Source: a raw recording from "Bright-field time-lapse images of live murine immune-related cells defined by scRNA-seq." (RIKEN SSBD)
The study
The depositors filmed single live mouse cells, then isolated each with an automated cell picker and assigned its type by single-cell RNA sequencing. One set covers three cell lines (T cell, leukemia, hematopoietic progenitor); the other covers primary blood CD4+ T, CD8+ T and B cells.

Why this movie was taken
It is one of many recordings pairing a cell's appearance with its sequenced type; it was not chosen for any event. The picked cell is from the leukemia line; the lines were imaged as a mixture (inferred from the file name). Greyscale bright field, Nikon Ti2-E, 20x objective, one focal plane; brightness is optical contrast and depends on focus, not a reporter. 30 frames, 1 min apart, 0 to 29 min. The field is a 32 x 32 µm crop, enlarged 4x to 0.08 µm per pixel, with one fixed contrast and no frames dropped or averaged. The crop appears re-centred on the cell in each frame (inferred), so travel cannot be read and neighbours or debris may shift. Any other cell in view is of unknown type. No treatment or stimulus is recorded; medium, temperature and substrate are unknown.

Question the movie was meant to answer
What do the cell's shape, outline and internal texture look like over 29 min, and do they change?

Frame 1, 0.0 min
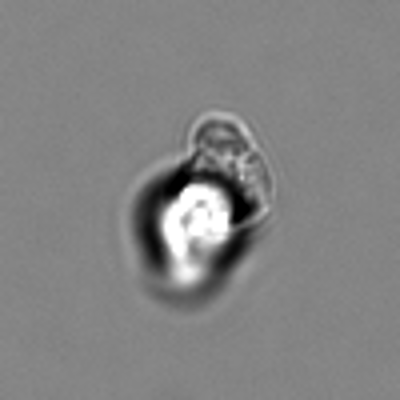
The subject is a single living mouse leukemia cell, later picked and typed by sequencing. Blood-lineage cells like this have a large nucleus, a thin rim of cytoplasm and an actin-myosin cortex under the membrane. Cortical tension rounds them up; in other leukocytes, local actin polymerisation pushes out thin lamellae, while myosin contraction draws in the rear or drives out pressure-filled blebs. With no stimulus recorded, the movie asks how much this cell reshapes itself unprompted over 29 minutes.

The cell is already strongly polarised. A thick, rounded body, which probably holds the nucleus, refracts light strongly and appears to sit above the focal plane. From one side it extends a thin, sharply focused sheet roughly 5-7 µm across, with a crisp lobed margin and fine granular texture, so the sheet probably lies flat near the substrate. The opposite end of the body tapers and blurs, as a raised rear might. This arrangement fits a crawling cell with a lamella in front, but a single frame cannot show whether the sheet is advancing, retracting or adherent. A broad bleb, or a second flattened cell or fragment pressed against the body, remains possible. Whether sheet and body change shape together will help decide.

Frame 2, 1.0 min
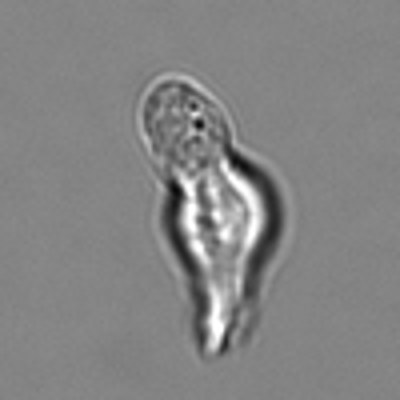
The cell has stretched from about 16 to 22 µm in a minute and now has the form of a crawling leukocyte: thin leading lobe, thicker body and narrow tail. Yet almost all the new length lies at the tail end. Against the static background the lobe's outer margin stays within about 1 µm of its place, while the tail tip lands about 8 µm farther out and the body shifts about 5 µm to one side. The lobe is therefore probably the attached part, and the raised, loosely held body has probably swung round it and come down flat; myosin squeezing the body into a tail could add length. Actin may be reshaping the lobe, which is now smooth, rounded and about 7 µm wide in place of the side-spread sheet, but it has not pushed the front forward.

The body refracts less strongly and its internal texture is resolved, as expected if it has dropped toward the focal plane. Its narrow end carries a forked tip, resembling a uropod. The lobe holds small, dense-looking granules, probably vesicles, and grades into the body, making a second cell or fragment less likely.

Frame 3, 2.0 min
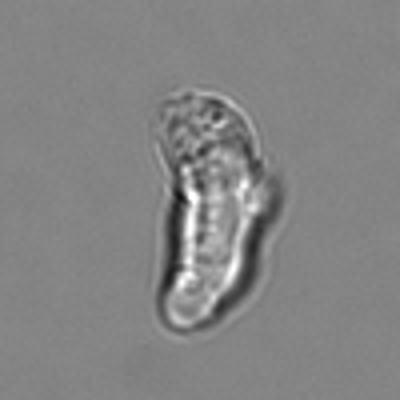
The cell has probably pulled in its tail. It has shortened from about 22 to 19 µm, and the narrow, forked tip has become a blunt, rounded end. Myosin contraction at the rear is the likely driver. The lobe's margin has kept its place to within about 0.5 µm, but the tail tip has come in by more than 2 µm and swung about 4 µm sideways, so any adhesion there was weak and short-lived. The blunt end is also wider than the old tail, while the mid-body bulge has slimmed to a nearly parallel-sided tube. Cytoplasm, and perhaps the deformable nucleus, has therefore probably shifted rearward. A pressure-driven swelling of the rear, or a tilt of the cell, could contribute.

Just behind the front lobe, one flank keeps a small, blurred bump about 2-3 µm across. This may be a bleb lifted above the focal plane, or what remains of the former shoulder. The thin lobe persists at the same end, so polarity is kept, but its granules have rearranged and part of its smooth edge has become faint and uneven, consistent with local actin remodelling.

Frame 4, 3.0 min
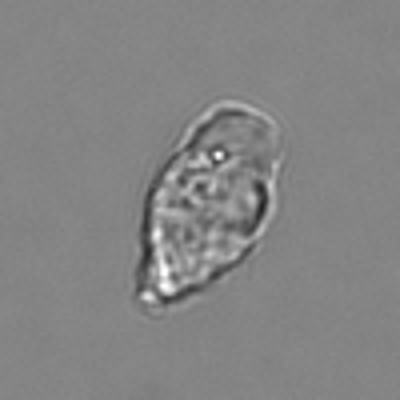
The cell is moving forward: its front lobe has gained about 2 µm of ground while the rear has been drawn up about 5 µm behind it, shortening the cell slightly to roughly 18 µm. Actin growth in the lobe and myosin contraction in the rear would together give this step. At the same time the narrow tube has widened into a teardrop body about 9-10 µm across. The body's strong refraction has weakened and its granular interior is now resolved, so it has probably settled onto the substrate as lateral cortical tension eased. A tilt of the cell could add to this.

The front lobe is now smooth and nearly free of granules, which lie behind it with one highly refractile vesicle or droplet at its base. A dense actin meshwork that excludes organelles, as in other leukocyte lamellae, would explain this. The flank bump is gone; a dark crescent lies there just inside a thin margin, probably a step in thickness where a bleb or shoulder was absorbed.

The rear tapers again to a small, refractile knob, so the blunt end at 2 min was a passing state rather than lasting tail loss. Front-rear polarity is kept.

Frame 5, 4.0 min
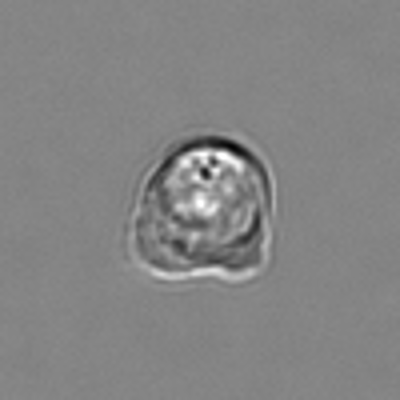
The cell has drawn its tail in to the end that carried the lobe. It has shortened from about 18 to 12 µm, and all of this comes from the rear: against the static background the old lobe end has moved by less than 1 µm, while the tail end has come up 4-5 µm and lost its taper and knob. Myosin contraction has probably gathered the cytoplasm into a thicker body, so the smooth lobe has rounded into a strongly refracting dome without giving ground.

At the former rear, a thin, broad skirt about 11 µm wide now fringes the body, with two shallow lobes and an indented margin. Over nine-tenths of it lies on ground the body already covered a minute ago, so it is more likely a thin margin left as the thick body drew back than new actin-driven spreading. Reversed polarity is possible but not yet shown.

Dark granules now cluster beneath the dome, within about 1 µm of where the bright vesicle sat, so they probably include that vesicle, its contrast inverted by a change in height. Because this vesicle and the dome have kept their place, a pivot or roll that swapped the ends is unlikely. The dark crescent persists on the same flank and probably marks the step from thick body to thin margin.

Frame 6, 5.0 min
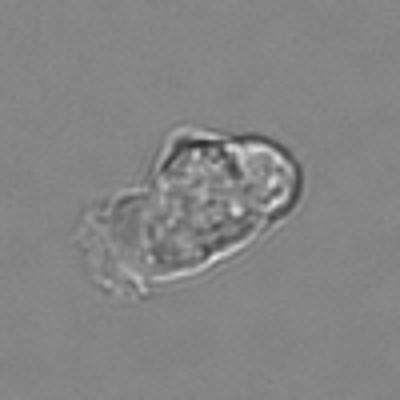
The cell has re-extended from about 12 to 19 µm by pushing out at both ends, which gives the first real sign that polarity may be reversing. From the skirt end a very thin, ragged sheet reaches about 3 µm beyond the earlier outline, past the granular body. Its folded, spiky margin resembles ruffles and short protrusions driven by patchy actin polymerisation; a trailing edge with retraction fibres could look similar, but this sheet covers new ground.

The dome at the opposite end has bulged outward by about the same distance into a rounded, still strongly refracting knob about 6 µm across, set off by a shallow neck. This could be a uropod-like rear pinched by myosin contraction, or a broad bleb, although the granules inside it argue against a fresh, organelle-poor bleb. Between the ends, the body's strong contrast has given way to evenly resolved granules, so it has probably flattened.

A thin, angular shoulder also juts from one flank, perhaps a second protrusion. The cell's long axis points in a new direction, but the body has stayed in place and given up little ground, so new protrusions have turned the axis more than any pivot has.

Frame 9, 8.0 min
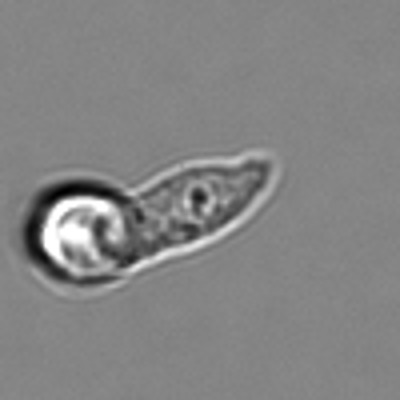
The cell has moved much of its contents into the formerly ruffled end and is now crawling that way. By 6 min a granule-filled lobe about 8 µm wide had replaced the ragged sheet, joined to the body by a waist, so cytoplasm had flowed in. At 7 min the lobe spread into a broad, flat hammerhead about 10 µm across with a thin side lobe. Within the next minute it became a strongly refracting ball about 8 µm wide.

Against the static background this end has gained about 5 µm of ground since 5 min, while the opposite end has followed by about 2 µm. The ragged sheet was therefore a protruding front, and polarity has reversed: the end that carried the lobe at 1-3 min is now the rear. Cortical myosin contraction with loss of adhesion probably rounded and lifted the front in the last minute. A large pressure-driven bleb or an upward tilt could look similar; the ball may hold the nucleus.

The opposite knob had already flattened by 6 min, so it was not a stable uropod as I suggested. That half, with one dark, haloed vesicle or droplet, has since tapered to a narrow tip and probably serves as a tail.

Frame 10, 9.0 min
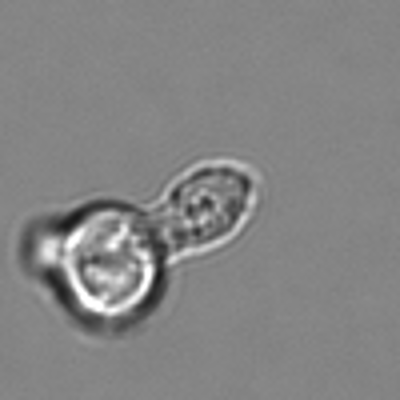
The cell's rounded front has swollen and drawn back toward its rear, while the rear tip holds its place. The tapered half has shortened from about 12 to 8 µm, but against the static background its tip has moved by less than 0.5 µm; the shortening comes from the round part, whose centre has moved nearly 4 µm back toward it. The tip has become a blunt lobe, joined to the body by a neck about 4-5 µm wide. The rear may be anchored there, and cortical contraction after the front lost its grip would pull the body back. Some cytoplasm has probably passed through the neck too, since the rounded part has grown from about 8 to 9-10 µm along its longer axis. Its granular interior is now resolved, making an organelle-poor bleb less likely than a rounded cell body, though a shift in height could also reveal this texture.

On the side away from the rear lobe, a new blurred, refractile knob about 3 µm across projects from the body. A pressure-driven bleb above the focal plane fits best, but a raised actin protrusion or attached debris is possible.

In the rear lobe, several small dark granules have replaced the single haloed spot, perhaps through crowding or a focus change.

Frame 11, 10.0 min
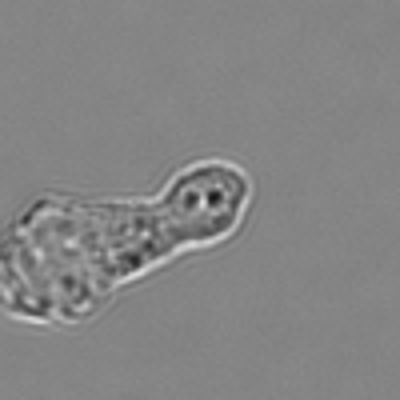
The cell is advancing: its rounded body has flattened and spread forward, probably as cortical tension eased and adhesion resumed, and the rear has begun to follow. Strong refraction has given way to resolved granular texture, and the ball has become a wedge about 9 µm wide that widens away from the narrow lobe. The front has gained at least 4 µm in the minute and the rear tip nearly 2 µm, measured against the static background. The cell is now at least 20 µm long, with its far end cut off, so I cannot tell what that margin is doing. The 9 min knob is no longer distinct: a bleb could have been reabsorbed or overtaken by spreading, although a drop in height could also hide it.

The opposite lobe has shrunk slightly into a rounded, uropod-like knob about 5-6 µm across. Dark granules now crowd the adjoining body, while two dark, haloed vesicles or droplets stand out in the knob. Myosin contraction may be pushing cytoplasm forward. Because the front extends while this end trails in the same direction, the knob is very probably the rear.

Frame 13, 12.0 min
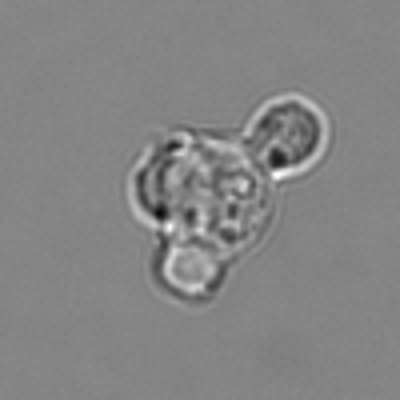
The cell's rear has caught up with its front, completing a step forward, and the body has switched to pushing out rounded, bleb-like lobes. By 11 min the flat wedge had become an oval body about 10 by 12 µm, sharply necked from the persistent rear knob, with a small ragged protrusion at its far end. In the same two minutes the knob moved about 5 µm in the direction of travel, so most of the shortening came from the rear being pulled in, probably by myosin. The thin front margin may have withdrawn a little, but the body kept the ground it had won, so the net advance is real.

A minute later, a smooth, strongly refracting lobe about 5-6 µm wide bulges where that protrusion was, and a shallower cap swells from the adjoining flank. Their few resolved organelles suggest blebs, where pressure lifts membrane off a weakened cortex. The dark arc inside the cap might be the former body edge. An out-of-focus, actin-driven lobe could look similar, and blebbing alone does not show that the cell is dying.

The knob has rounded but kept its size, about 6 µm, with one large dark vesicle or droplet by the neck.

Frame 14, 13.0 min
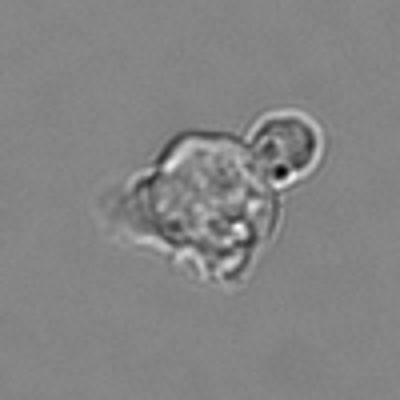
The cell has largely withdrawn the smooth lobe opposite the rear knob and is now pushing a thin sheet from the neighbouring flank. The lobe, about 5-6 µm wide a minute ago, has collapsed into small, ragged folds up to about 3 µm long. This supports the bleb reading: in other cells, actin reassembles under a bleb's membrane and myosin pulls it in within a minute or two, often wrinkling it. Conversion into small actin ruffles could look similar.

Where the shallow cap stood, a weakly refracting sheet with no resolved organelles reaches about 4-5 µm beyond the granular body. Its margin fades out, so it may be a very thin lamella or a ruffle tilted out of focus. The cell has probably swung back from pressure-driven to actin-driven protrusion on that side.

The body stays rounded, about 10 µm across, with its granules rearranged. The necked knob keeps its size and large dark vesicle or droplet, so it remains the cell's most stable feature.

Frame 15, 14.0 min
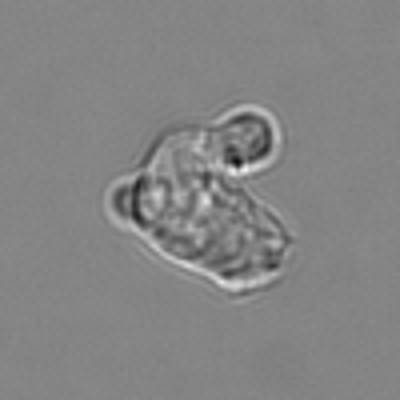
The cell has filled a new, blunt lobe with cytoplasm beside the rear knob and withdrawn its ragged folds. The rounded body, about 10 µm across, is now an oblong about 13-14 µm long and 7-8 µm wide. Granules reach almost to the lobe's margin, so contents have flowed in behind it rather than actin alone pushing out a thin sheet. Myosin squeezing the body probably drove this, with local actin growth or cortical weakening setting the direction.

At the opposite end, the faint sheet has given way to a smooth, clear bulge about 2.5-3 µm long, with a dark arc at its base that probably marks the former body edge. This fits a bleb, so the switch to actin-driven protrusion I proposed at 13 min was brief or mistaken.

The knob keeps its dark vesicle or droplet and nearly its size, but now projects from the flank beside a deep cleft. It is stable, yet no longer marks a clear rear.

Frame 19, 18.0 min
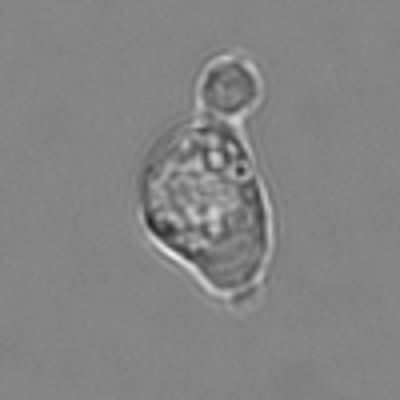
The cell keeps changing its site of protrusion, and its long-lived knob has been drawn out and reshaped. By 15 min the earlier flank bleb had been absorbed and the blunt lobe carried thin, refractile folds, probably actin ruffles. A smooth, organelle-poor lobe replaced them within a minute, while the knob broadened into the body.

By 17 min an organelle-poor extension about 7 µm long, with granules at its tip, rose from a rounded, granular body, and a small pointed protrusion stood on one flank. The extension stands on the knob's site, whereas the smooth lobe had lain nearly 20 µm away from its tip and was withdrawn. The dark vesicle or droplet at its base has moved only about 1-2 µm a minute, so the cell has not swung round: the knob probably stretched or gave rise to this extension, and the point is a separate, new protrusion. Pressure-driven flow or actin growth could have pushed it out.

The extension has now rounded, in the same place, into a 5 µm ball on a narrow neck, probably through cortical contraction, and the point is gone. The haloed vesicle stays in the body, so the ball is not simply the old knob with its contents. The opposite end is smooth and granule-poor, perhaps a new lobe.

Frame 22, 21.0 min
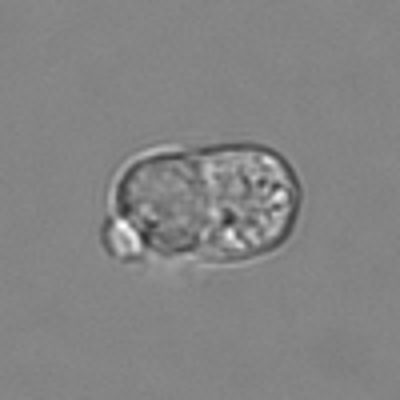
The cell has turned its axis by pushing a new organelle-poor lobe from a flank, constricted behind it, then drawn both halves together. By 19 min both the ball and the smooth opposite end had been withdrawn, and a weakly refracting lobe with ragged folds, probably actin ruffles, extended from the side between them. The granular body, about 9 µm across, and its bright-dark vesicle stayed within about 2 µm of their place, so this was new growth on the flank more than a swing of the whole cell. The cell's centre moved about 6 µm toward the lobe by 20 min, a second burst of displacement.

By 20 min the lobe was smooth, about 7 µm wide, and bore a thin spike; a waist about 5 µm wide separated it from the body. A cortical myosin band could create this waist. It has since widened into a 15 by 9 µm oval, mainly as the lobe drew back toward the granular half, so cytokinesis is unlikely.

The granules remain mostly in one half. The smooth half may contain the nucleus or an organelle-excluding cortex; bright field cannot distinguish them. A refractile knob about 3 µm across at its margin may be the retracted spike or a bleb.

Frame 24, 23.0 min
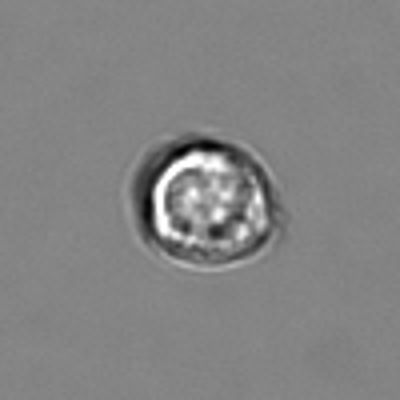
The cell has given up its two-part shape, briefly pushed out two separate lobes, then drawn everything into a near-sphere. By 22 min the body was about 10 µm across and bore a granule-containing knob about 5 µm wide and, beside it, a thinner, granule-poor lobe about 6 µm across. The first resembles a cytoplasm-filled protrusion or uropod, the second an actin-rich lamella or a flattened bleb; competing sites of cortical activity could produce both.

Within the next minute both were gone, leaving a strongly refracting body about 11 µm across, with only faint, short spikes on one flank, perhaps retraction fibres or collapsed folds. Global myosin contraction with loss of adhesion would explain this, although an elongated cell tipped on end could also look round. Dark vesicles or droplets remain inside.

The return to one body without a waist further weakens cytokinesis as an explanation for the earlier constriction. Rounding alone does not indicate mitosis or death, since this cell recovered from similar rounding before.

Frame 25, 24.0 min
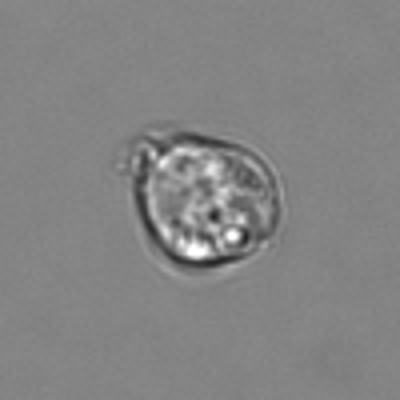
The cell stays rounded but has begun to break symmetry again, putting out a small, folded protrusion about 2-3 µm across, roughly opposite the flank where faint spikes stood a minute ago. Its ragged, refractile edges suggest local actin ruffling, although a small wrinkling bleb or a gathered membrane remnant could look similar. The spikes are no longer visible, so they were probably withdrawn.

The body's strong refraction has given way to resolved granules, yet its footprint remains about 11-12 µm across. The cell has therefore probably settled or rolled relative to the focal plane, perhaps flattening slightly, rather than spread widely. With no long axis revealed, the tipped-on-end explanation at 23 min gains no support.

A highly refractile vesicle or droplet, about 1.5 µm across, now lies near the margin. It may be one of the earlier dark ones at a different height, so it need not be new. The outline remains continuous and the contents keep rearranging, with no visible sign of division or fragmentation.

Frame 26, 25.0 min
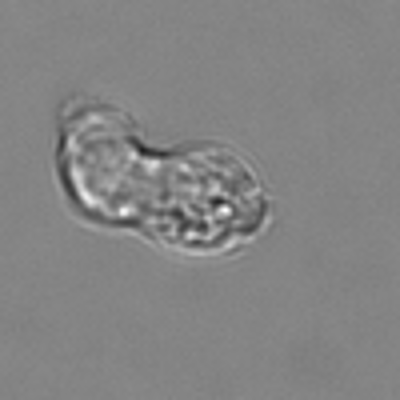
The cell has broken out of its rounded state and repolarised, pushing a broad lobe from the side where the small folded protrusion stood a minute ago. It has lengthened from about 11-12 to 17-18 µm while the granular body narrowed to about 8-9 µm. Contents have therefore probably flowed forward, with myosin squeezing the body and a local actin push or weakened cortex opening the way. An elongated cell tipping down flat could contribute, so that explanation, which I discounted at 24 min, remains open.

The lobe, about 6-7 µm wide, is smooth and granule-poor, and a thin, faint cap extends beyond a dark arc near its tip. The cap may be a lamella or a small bleb. The smooth interior could be the nucleus or an organelle-excluding actin meshwork.

Granules and the refractile vesicle or droplet stay in the opposite half, which ends in a small, creased bump, perhaps a forming rear. The shallow waist resembles the one that relaxed at 21 min.

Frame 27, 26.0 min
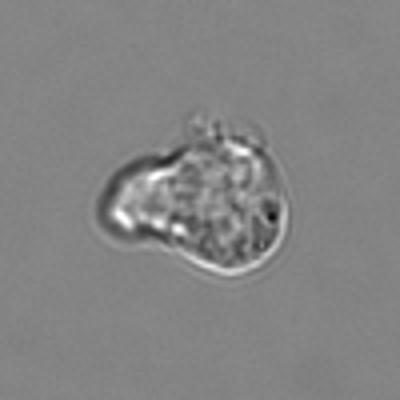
The cell has partly withdrawn the lobe it pushed out a minute ago, and its contents have probably flowed back into the granular half. It has shortened from about 17 to 15 µm, and that body has broadened from about 8-9 to 11 µm, with a smooth, rounded margin where the creased bump had been. The lobe has lost its thin cap and narrowed to a blunt, strongly refracting stub about 5-6 µm wide, so myosin contraction with loss of adhesion has probably lifted it above the focal plane. A tilt of the whole cell could look similar.

My reading of this lobe as the new front is therefore weakened; it may be turning into a rear, or polarity may simply have failed to hold. The body's flank now bears a thin, ragged fringe about 2 µm long, probably new actin ruffles or the folds of a collapsing bleb.

A dark vesicle or droplet lies close to the body's far margin. It may be the earlier bright one, its contrast inverted by a change in height.

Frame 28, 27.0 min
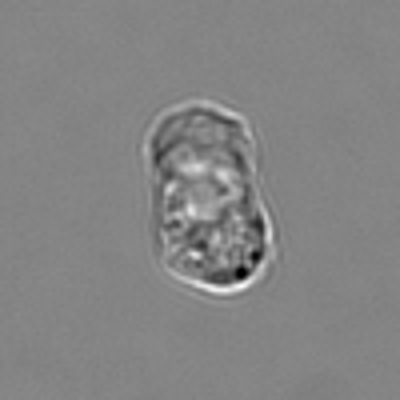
The cell has repolarised along a new axis, now ending in a broad, smooth cap about 8 µm wide and 3-4 µm deep. Against the static background the cap covers new ground within about 3 µm of where the ragged fringe stood a minute ago, and the strongly refracting stub is gone. Actin ruffles in the fringe have therefore probably grown into this organelle-poor lobe while myosin contraction emptied the stub into the body. A dark arc at the cap's base could mark the former body edge, which would also fit a broad bleb.

The cell may also have turned somewhat, since the dark vesicle or droplet near the opposite margin has shifted about 4 µm. But the stub lay about 10 µm from the cap's present site and would have had to swing much farther round the cell than the vesicle did, so a pivot alone does not explain the new front.

The cell remains about 15 µm long, but the body has narrowed from about 11 to 9 µm. Its texture is now resolved throughout, so it has probably settled more evenly near the focal plane. Two dark vesicles or droplets now stand out in the granular end; a height change could have revealed the second. The lobe that shrank to a stub at 26 min did not recover as a front.

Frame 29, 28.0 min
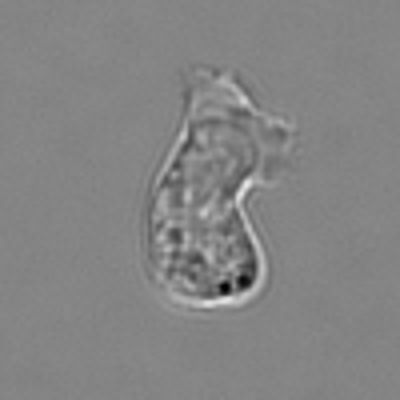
The cell has kept its new axis and extended along it, so the polarity set up at 27 min has held for at least a minute. It has lengthened from about 15 to 19 µm. Beyond the former cap, a very thin, organelle-free sheet now reaches about 4 µm ahead with a ragged margin, and a second, fainter flap juts about 3 µm from the adjoining flank. Patchy actin polymerisation is probably driving both. Their thin, folded form together with the net extension favours an actin-rich lamella over the broad bleb I left open, although a bleb collapsing into folds could contribute.

Behind the sheet, a smooth arc marks the step up to a thicker, granule-poor region, possibly the nucleus or cytoplasm moving forward. One flank has indented to a waist about 6-7 µm wide, perhaps through cortical contraction or simply beneath the spreading flap.

Granules and both dark vesicles or droplets stay in the broad, smooth opposite end, now the likelier rear. Because the pair persists, it is not a momentary focus effect.

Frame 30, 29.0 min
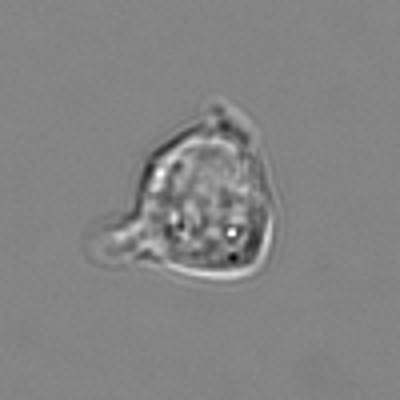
The cell has drawn its front back and gathered into a compact body, so the polarity set up at 27 min lasted only about two minutes. It has shortened from about 19 to 14-15 µm, and the waist has vanished as the body broadened to about 11 µm. Myosin contraction with loss of front adhesion probably pulled the thin sheet into the folded, 3 µm remnant that still caps this end.

From the flank opposite the former flap, a blurred protrusion about 4 µm long and 3 µm wide now projects. It may be a pressure-driven bleb or a raised actin pseudopod. A roll about the long axis could instead have carried the flap round, though the vesicle pair stays in the same rear corner.

One of that pair now looks bright and the other dark, supporting the earlier idea that height inverts their contrast.

Over 29 minutes the cell has repeatedly spread, rounded and repolarised without visible division or fragmentation, so no single outline defines it.

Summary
This leukemia cell repeatedly remodels itself, and crawls in bursts, without a recorded stimulus. Actin polymerisation probably pushes out thin sheets and ruffles, while myosin contraction drives blebs, pinches necks and rounds the body, moving cytoplasm and organelles between ends. These roles are inferred from other leukocytes because nothing is labelled.

The cell began with a thin sheet beside a thick body (0 min). It stretched to about 22 µm at 1 min as its body swung down and a tail extended behind a stationary lobe, then drew that tail in by 4 min. A new sheet at the former rear (5 min) became a front: from 5 to 13 min the cell kept one axis, and its centre moved about 11 µm while a necked rear knob was pulled along. The front rounded at 8 min and spread again at 10 min; bleb-like lobes and sheets followed at 12-14 min. New protrusions then turned the axis at 17 and 19 min, with a second burst of displacement to 20 min. A waist formed by 20 min and relaxed at 21 min. The cell became nearly spherical at 23-24 min, repolarised at 25 min, switched axis at 27 min and drew in its front by 29 min. It showed no visible division or fragmentation.

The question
The movie answers clearly for shape and outline: both change markedly, often within a minute. The cell ranges from a compact, nearly round body about 11-12 µm across (24 min) to an elongated form about 19-22 µm long (1, 5 and 28 min). Its margin can be smooth, ragged, bleb-like or necked (5, 13 and 29 min). Travel can also be read, because the faint background pattern is static: the cell had left its starting footprint by 20 min and ended about 12 µm from its start, whereas a rounded T-cell-line cell measured the same way ended within about 1.5 µm.

Texture is answered only partly. Granules and a few vesicles or droplets rearrange, and some lobes are organelle-poor. However, much of the shift from strong refraction (0 min) to resolved granules (5 min) could reflect height or tilt in a single focal plane. The nucleus is never identified, and one cell cannot define its type.

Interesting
1. Front-rear polarity lasted very different times: one run held for about 8 min at roughly 1.4 µm/min (5-13 min), but later axes lasted only 1-3 min (17-29 min). A well-formed rear may stabilise direction; in neutrophil-like cells a strong, myosin-rich rear resists reorientation and weakly polarised cells reverse more readily (PMC8595366). I am confident of the displacement and of the reversal at 4-8 min, since the ends kept their places, less so of the cause. Faster 3D imaging of F-actin and myosin, with ROCK inhibition, would test it.

2. A knob about 6 µm wide kept a dark vesicle or droplet and trailed some 8 µm in the direction of travel while other protrusions turned over (9-13 min); it was later drawn out from the same site (17 min). This fits a uropod, though a trapped lobe is possible. My confidence is good in its persistence and trailing position, low in its molecular identity. Labelling CD44 and phospho-ERM would help.

3. Organelle-poor lobes recur opposite granular regions (3, 20, 25, 28 min). They could hold the nucleus, a dense actin meshwork or bleb fluid. I am fairly sure of the segregation, unsure of its cause. Live DNA, F-actin and membrane dyes, with LysoTracker and a lipid-droplet dye, would distinguish these.

